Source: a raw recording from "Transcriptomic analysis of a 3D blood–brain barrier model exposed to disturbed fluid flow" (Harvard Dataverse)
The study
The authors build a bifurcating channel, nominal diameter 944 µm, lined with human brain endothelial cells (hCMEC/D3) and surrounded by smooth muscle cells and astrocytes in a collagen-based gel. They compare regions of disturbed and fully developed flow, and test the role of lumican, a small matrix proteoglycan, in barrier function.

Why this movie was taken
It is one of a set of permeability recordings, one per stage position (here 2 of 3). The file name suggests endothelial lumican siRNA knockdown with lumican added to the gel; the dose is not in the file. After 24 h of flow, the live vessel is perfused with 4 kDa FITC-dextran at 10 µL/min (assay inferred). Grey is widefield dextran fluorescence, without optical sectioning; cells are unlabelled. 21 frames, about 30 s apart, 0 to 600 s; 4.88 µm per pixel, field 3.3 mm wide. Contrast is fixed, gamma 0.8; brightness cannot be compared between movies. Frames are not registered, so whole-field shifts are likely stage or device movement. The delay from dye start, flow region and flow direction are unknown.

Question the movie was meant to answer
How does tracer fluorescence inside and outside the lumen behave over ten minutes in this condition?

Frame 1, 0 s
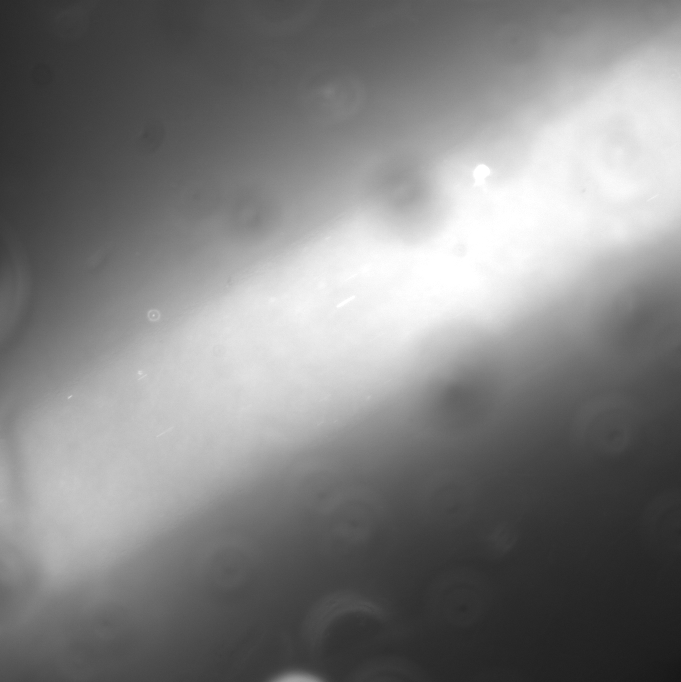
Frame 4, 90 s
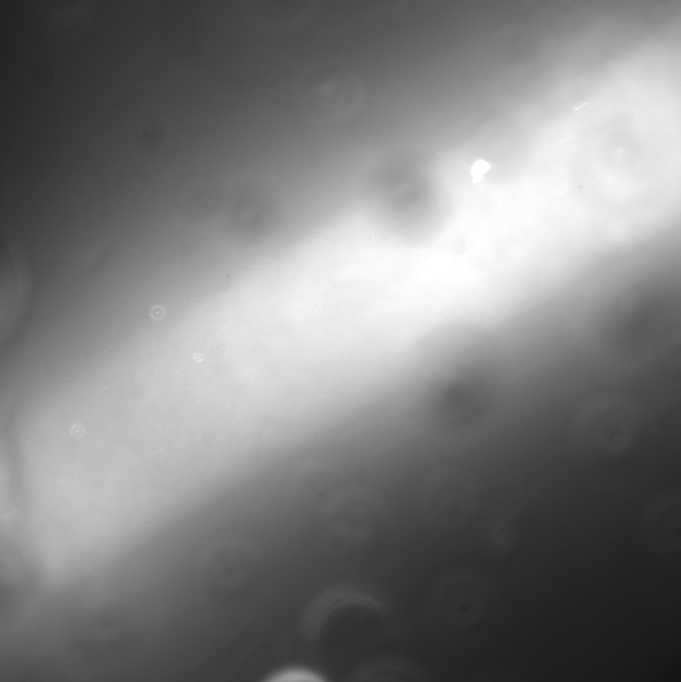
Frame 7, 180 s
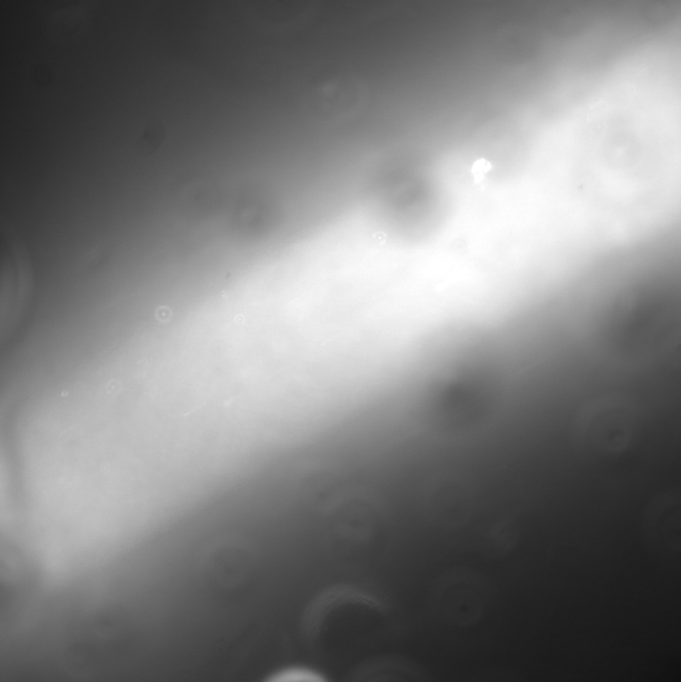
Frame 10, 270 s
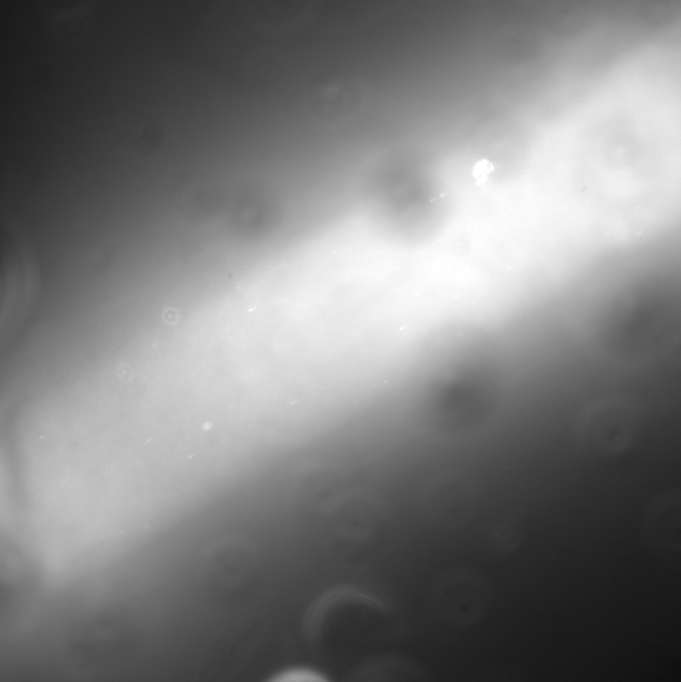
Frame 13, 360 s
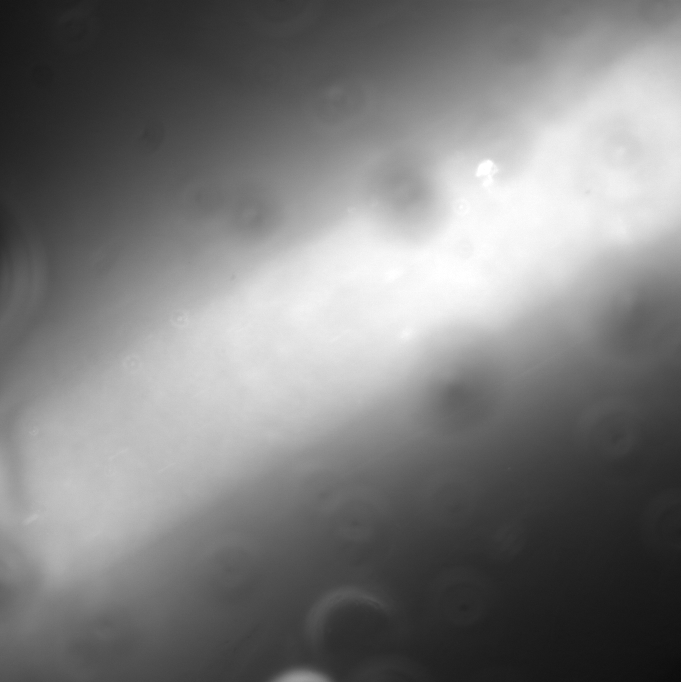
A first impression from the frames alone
Gel fluorescence dips, then rises on both sides while the lumen stays almost constant. Seen: the earlier measurements give a low point at about 120–210 s. By 600 s the gel 150–500 µm from the wall is 14–17% brighter on the short-halo side and 11–12% brighter on the other, against about 2% in the lumen. No focal plume forms. Established: widefield blur of lumen light should scale with the lumen, and hCMEC/D3 layers pass 4 kDa dextran. Inference: diffuse paracellular crossing is the likeliest source, at first masked by a fading background. A slow focus change could imitate part of it.

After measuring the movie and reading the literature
Late dye leak, early dip from vessel movement
Dye does brighten the gel on both sides of this artificial brain vessel, as ordinary leakage would, but the dip before it is best explained by a slight movement of the vessel and a fading background glow, not by a change in the vessel wall.

A vessel lined with brain endothelial cells is filled with a small fluorescent dextran, and the question is whether dye enters the gel around it. The first reader reported a dip and then a rise on both sides, with a near-constant lumen, and suggested diffuse crossing first masked by a fading background.

The tests that would settle the source, an impermeant tracer and optical sections, do not exist for this recording. What can be measured follows.

The rise is real. It appears on both sides in 4 of 4 movies with measurable walls, this one included, though two of them may show one vessel. Here the lower gel, 150-500 µm from the wall, ends 14% brighter while the lumen varies by 2.6%; the upper gel gains 6%, so the reported 11-12% was not reproduced. Both gels outgrow a scaled, shifted copy of an earlier profile, so this is not lumen blur alone.

The dip is different. It is clear below (-5% at 120 s) and almost absent above (-0.8%), and 0 of 3 other movies with measurable walls show it. Both walls move together by about 30 µm early on and then return, by amounts that differ along the vessel, while a speck elsewhere stays still. The far field fades too. Motion alone is not enough in two of four windows. But subtracting the measured shift and the measured far-corner fade, with nothing fitted, removes the dip on both sides and leaves a steady rise from the first frame. The upper slope still grows by about 30%, and the corner correction cannot be transferred to movies whose corners brighten. Neither the source of the fade nor the cause of the movement is known.

Widefield images project the whole depth of gel and vessel onto one plane. That projection, with a fixed measuring region, is what lets movement look like a dip. It could also feed a focus change into the rise: the wall gradient softens by 10-12%, although most gel features keep their contrast.

The paper measures exactly this rise, as dI/dt outside the lumen. One practical point remains. With that formula the fitted slope depends on the period: below the vessel -2.8E-6 cm/s over frames 1-7, 2.4E-6 over the whole movie, 4.4E-6 at the end; above it -0.5, 0.7 and 3.8E-6. These are uncalibrated and our region is not the authors', so they say nothing about the published numbers. I conclude that the rise is very probably ordinary leak and the dip movement plus background, with nothing that needs a change in barrier.

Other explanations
1. Slow defocus produces the rise. FOR: maximum wall gradient falls about 12% and 10%; a blur term lowers misfit from 1.45 to 1.09. AGAINST: most gel features keep contrast; blur needed is about 150 µm; pos1 and other8 also lose wall gradient, as leak would cause. About 10%; a partial contribution is not excluded.
2. Lumen blur alone. AGAINST: lumen varies 2.6% while the lower gel gains 14%. About 3%.
3. Delayed onset or speeding of leak. FOR: raw late slope is greater; first fits with a quadratic term improved rms (0.249 -> 0.210; 0.202 -> 0.144); upper corrected slope rises about 30%. AGAINST: after measured corrections the early slope is already 77% (upper) and 91% (lower) of the late one, and a quadratic adds almost nothing; pos1 and other8 rise from frame 1. About 3%.
4. Photobleaching as cause of the fade. AGAINST: pos1 of the same acquisition shows no corner fade. Light from outside the field or dye leaving the device remain open.
5. Vessel dilation. AGAINST: both walls first move the same way; small final separation of apparent edges (about 19 µm) is also what gel brightening would give.

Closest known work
PMC9700938 (source; opened), the nearest. Same: gel dextran rise in this model, read as permeability. Differs: no time course, dip, or correction for motion or fading in the passages read. What is left as new is only a technical note on this one recording.
PMC11941619 (passages opened). Same: 3D hCMEC microchannel in collagen, slope of tracer intensity against time gives P. Differs: about 100 µm channel, other tracers, region includes the lumen, initial slope after a filling step over 5-60 s; no dip or moving wall in the passages read.
PMC6551886 (passages opened). Engineered BBB microvessels with 10 kDa dextran permeability; method is referred elsewhere. No comparable curve seen.
PMC7576009 and PMC3315578 appeared in searches but were not opened.
No title or opening returned by 7 searches describes this dip and rise.

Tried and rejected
- Whole-frame registration: regions move differently; walls were tracked separately.
- Scale + shift + offset of one reference profile: residual grows to rms 1.45, so the halo is not simply rescaled.
- Gaussian defocus of the reference: needs about 150 µm blur and still leaves 1.09.
- Shift-only prediction of the lower dip at frame 6: close in two windows (-1.28 predicted, -1.14 observed; -1.42, -1.54), too small in two (-0.61, -2.05; -1.63, -2.48), so motion alone is not enough.
- Fit with free shift and exponential terms: collinear and fitted to the curves it explains; replaced by the measured-only correction.
- Corner subtraction in pos1 and other8: not valid there, since the corners brighten.
- Automatic wall detection in pos1 jumped late on the upper side; the fixed region was used.
- Landmark tracking first failed on a software argument; scores below about 0.6 in a check were not relied on.
- Full diffusion model not fitted: without optical sections the blur kernel is unknown.

